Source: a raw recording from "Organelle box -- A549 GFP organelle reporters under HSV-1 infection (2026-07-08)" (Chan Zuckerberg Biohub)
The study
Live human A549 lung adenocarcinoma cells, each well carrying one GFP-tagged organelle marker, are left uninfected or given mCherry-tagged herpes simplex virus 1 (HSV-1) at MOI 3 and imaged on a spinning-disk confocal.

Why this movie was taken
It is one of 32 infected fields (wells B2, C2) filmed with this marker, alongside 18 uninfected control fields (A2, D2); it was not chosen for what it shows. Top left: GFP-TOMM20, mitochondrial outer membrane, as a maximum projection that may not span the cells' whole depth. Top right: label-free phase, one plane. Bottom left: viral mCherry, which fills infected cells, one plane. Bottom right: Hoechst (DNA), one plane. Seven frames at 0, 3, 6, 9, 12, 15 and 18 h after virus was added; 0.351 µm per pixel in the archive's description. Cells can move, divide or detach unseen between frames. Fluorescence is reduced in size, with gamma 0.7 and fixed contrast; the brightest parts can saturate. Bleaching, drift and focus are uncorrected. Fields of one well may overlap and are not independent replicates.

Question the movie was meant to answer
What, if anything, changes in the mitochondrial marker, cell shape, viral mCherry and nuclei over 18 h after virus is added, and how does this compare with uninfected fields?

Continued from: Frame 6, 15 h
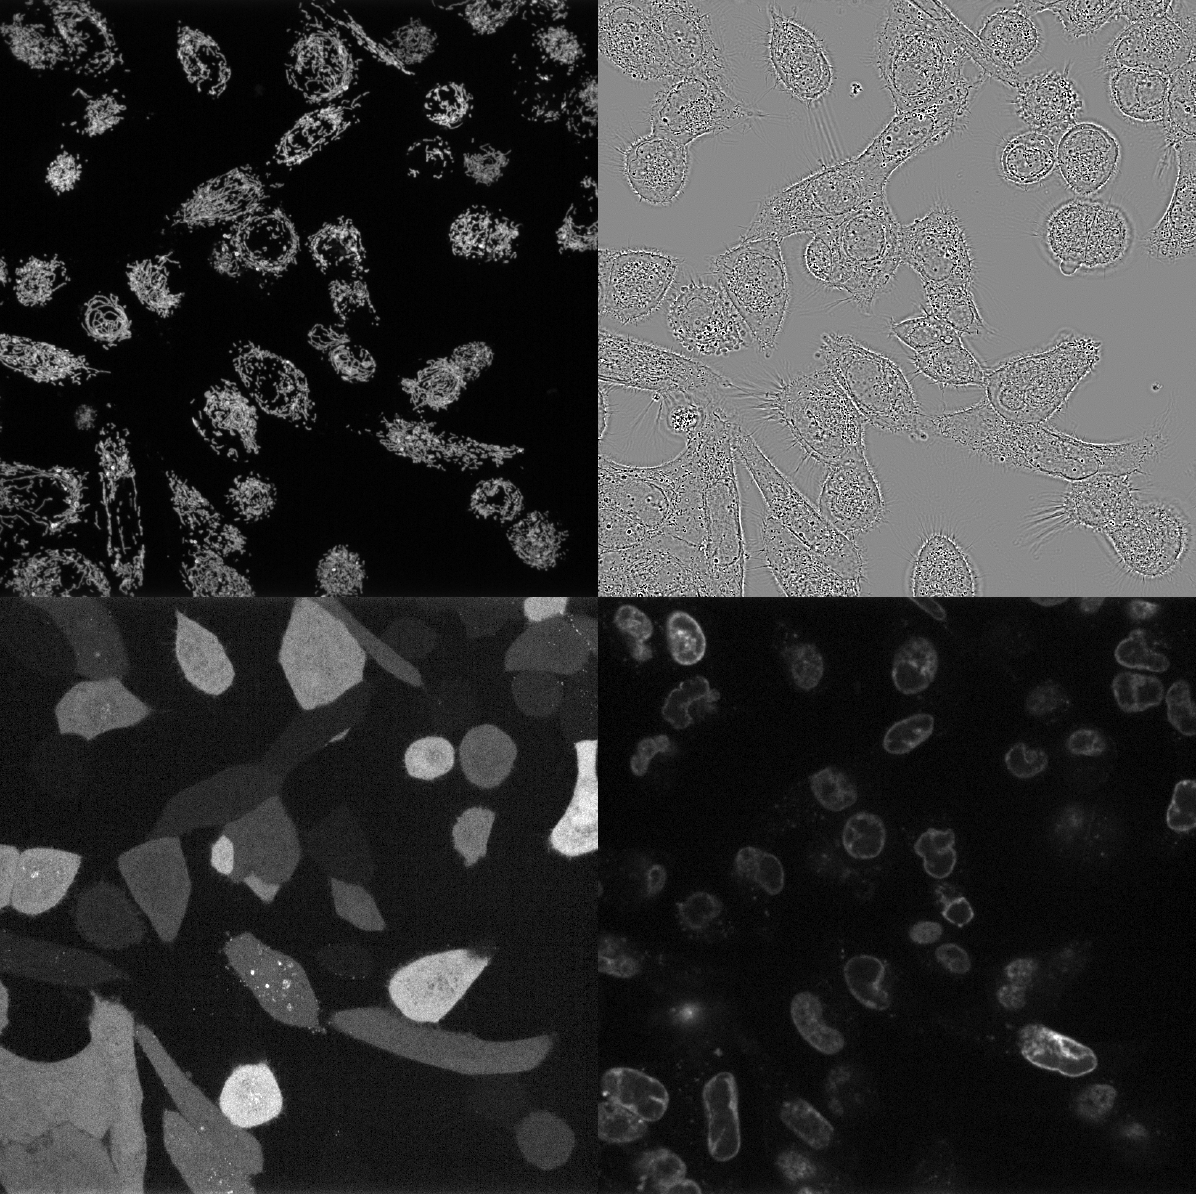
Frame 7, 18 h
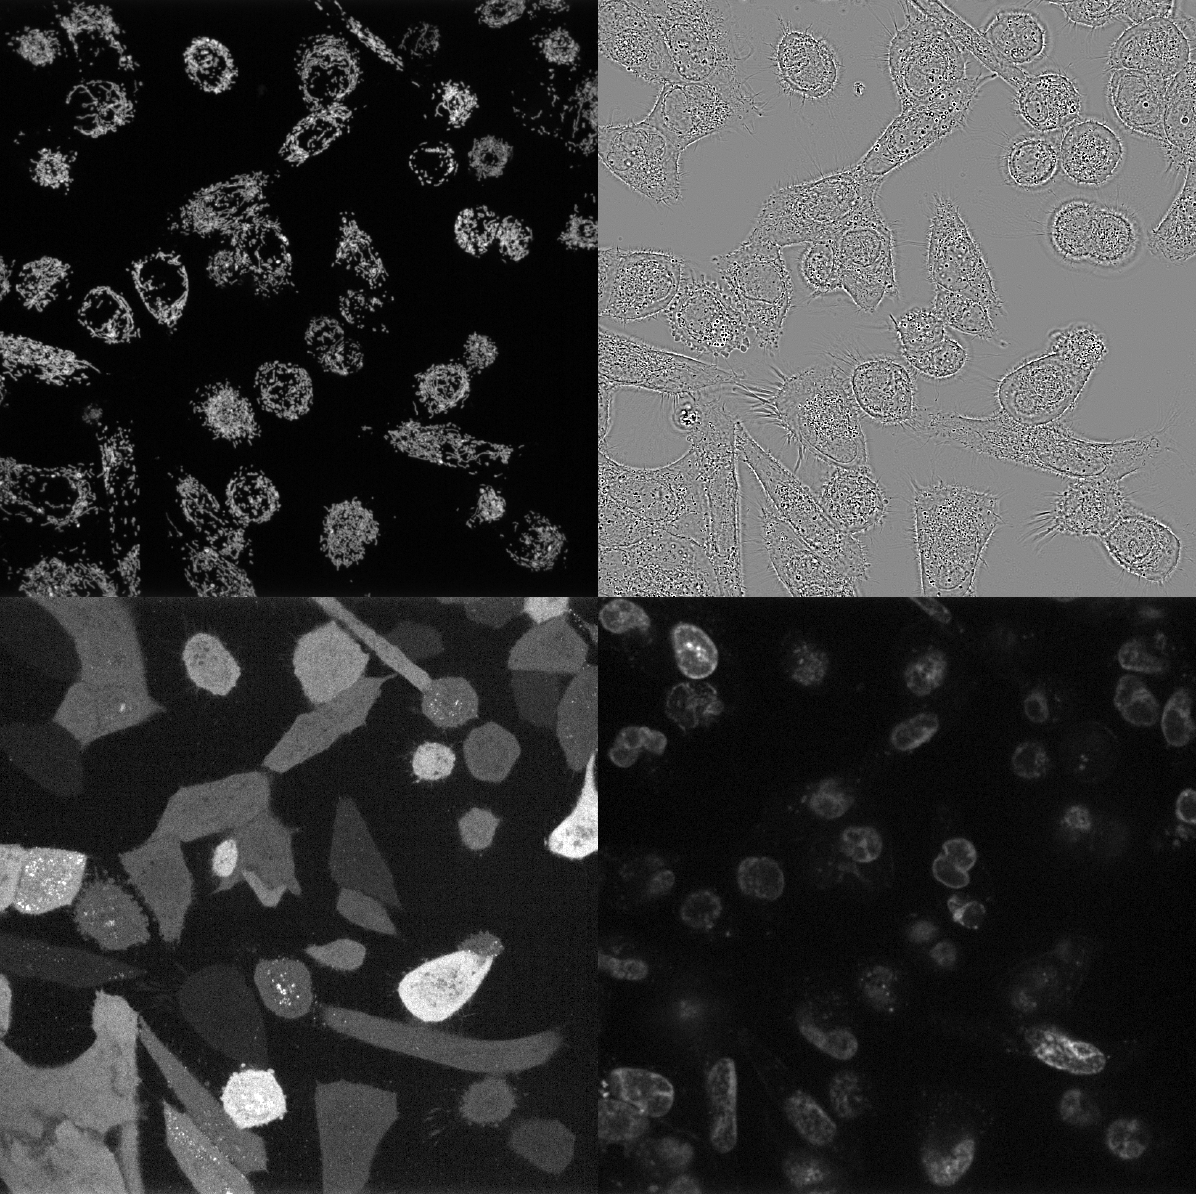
The infected population is now in late, unsynchronised infection, and mitochondrial fragmentation has spread even to cells that have not rounded. The narrow cell at lower left is the clearest case: its long parallel TOMM20 threads have become rows of short pieces along the same lines, while its outline barely changed. That favours fission in place, or lost fusion, over rounding as the cause. Its large neighbour has also lost most of its remaining threads. In other human cells, HSV-1 has been linked to fragmented mitochondria at 18 h [PMC8609356]. Longer strands persist in a few cells.

mCherry is now detectable around nearly every nucleus and rises strongly in the two joined upper-central cells. Puncta appear in several more cells, so clustering is probably a later stage. The first punctate cell has rounded, yet the dome at the bottom edge has probably spread into a flat, mCherry-positive cell, so contraction is not one-way.

The rounded cell that blebbed at 12 h, nearly dark at 15 h, now carries clear mCherry with puncta. It was therefore a late-expressing infected cell, and its earlier rounding and blebbing preceded visible reporter. In the abutting rounded pair nearby, one partner is still dark in the imaged plane, so either it escaped expression or its signal lies below detection.

No widespread lysis is visible.

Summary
HSV-1 expresses and copies its genome in the nucleus while the host cell remodels around it. At 0 to 3 h these A549 cells cycled and moved normally, with mostly threadlike perinuclear mitochondria and no detectable mCherry. By 6 h edges were pulling in and mitochondria formed longer, looser threads, before any nucleated cell was visibly mCherry-positive. By 9 h about 9 of 49 nuclei lay in mCherry-positive cells, and a few had become rims around dark interiors, probably because replication compartments pushed chromatin outward. Positive nuclei reached 27 of 46 at 12 h, 45 of 52 at 15 h and nearly all at 18 h, consistent with staggered first-round infection, although secondary spread is possible. Many cells contracted or rounded on retraction fibres, probably through altered tension and adhesion, sometimes before mCherry was visible; others stayed spread. TOMM20 threads shortened in some cells from 9 h and in most by 18 h, including in a narrow cell that kept its shape, favouring fission or lost fusion. No mitotic figure was seen after 0 h, and no widespread lysis by 18 h.

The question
Compared with three uninfected fields, the answer is largely yes. Uninfected sheets spread to cover 96 to 100% of the field, kept dividing (nuclei rose by about 65 to 85%), stayed mCherry-negative and essentially never showed hollow nuclei. This field shrank from 84 to 71% cover with almost no gain in nuclei; two other infected fields behaved alike. Mitochondria changed in two phases in all three infected fields: short pieces fell from 12 to 16% of labelled length to 7 to 8% by 6 to 9 h, then rose to 19%. In controls they rose slowly from 9 to 13% to 16 to 17%, largely as scattered pieces in crowded, spread cells. The late field-wide difference is therefore modest, and the evidence for fragmentation rests more on the infected fields' reversal and on single cells. Elongation at 8 to 12 h [PMC11045090] and fragmentation at 18 h [PMC8609356] are reported in other cells. Hoechst fell 34 to 58% in controls and 68 to 73% in infected fields, and TOMM20 also dimmed in both, so bleaching, dye loss or focus explains part. mCherry brightness predicts mitochondrial state poorly in single cells, and a few fields from two infected and two control wells cannot establish how variable the response is.

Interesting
1. Chromatin remodelling can precede mitochondrial fragmentation. At 9 h the large lower-left cell had a hollow nucleus but long threads, which were partly broken by 15 h and mostly short by 18 h. An early elongated phase may give way to fission or lost fusion as late viral products or stress accumulate. Moderately sure; test with faster imaging, an ICP8 reporter and inhibitors of viral DNA replication or Drp1.

2. Viral mCherry forms puncta that coarsen in the first punctate cell between 9 and 12 h, then hold steady, while others gain them by 18 h. They could be aggregates, lysosomes or assembly sites. The pattern is clear, its identity unknown; test with LAMP1, p62 and capsid staining, plus untagged virus.

3. Two cells with dim nuclei and Hoechst specks outside them at 0 h probably became the early hollow-nucleus cells at 9 h. Similar specks appear in uninfected cells, so they are not made by the virus. In other work, cell-cycle stage at infection predicts which cells express HSV-1 genes [PMC5676043], so prior state might matter, or this may be chance. Low confidence, with two cells tracked across gaps; test across all fields with a cell-cycle reporter and lysosome, mitochondrial DNA and mycoplasma checks.

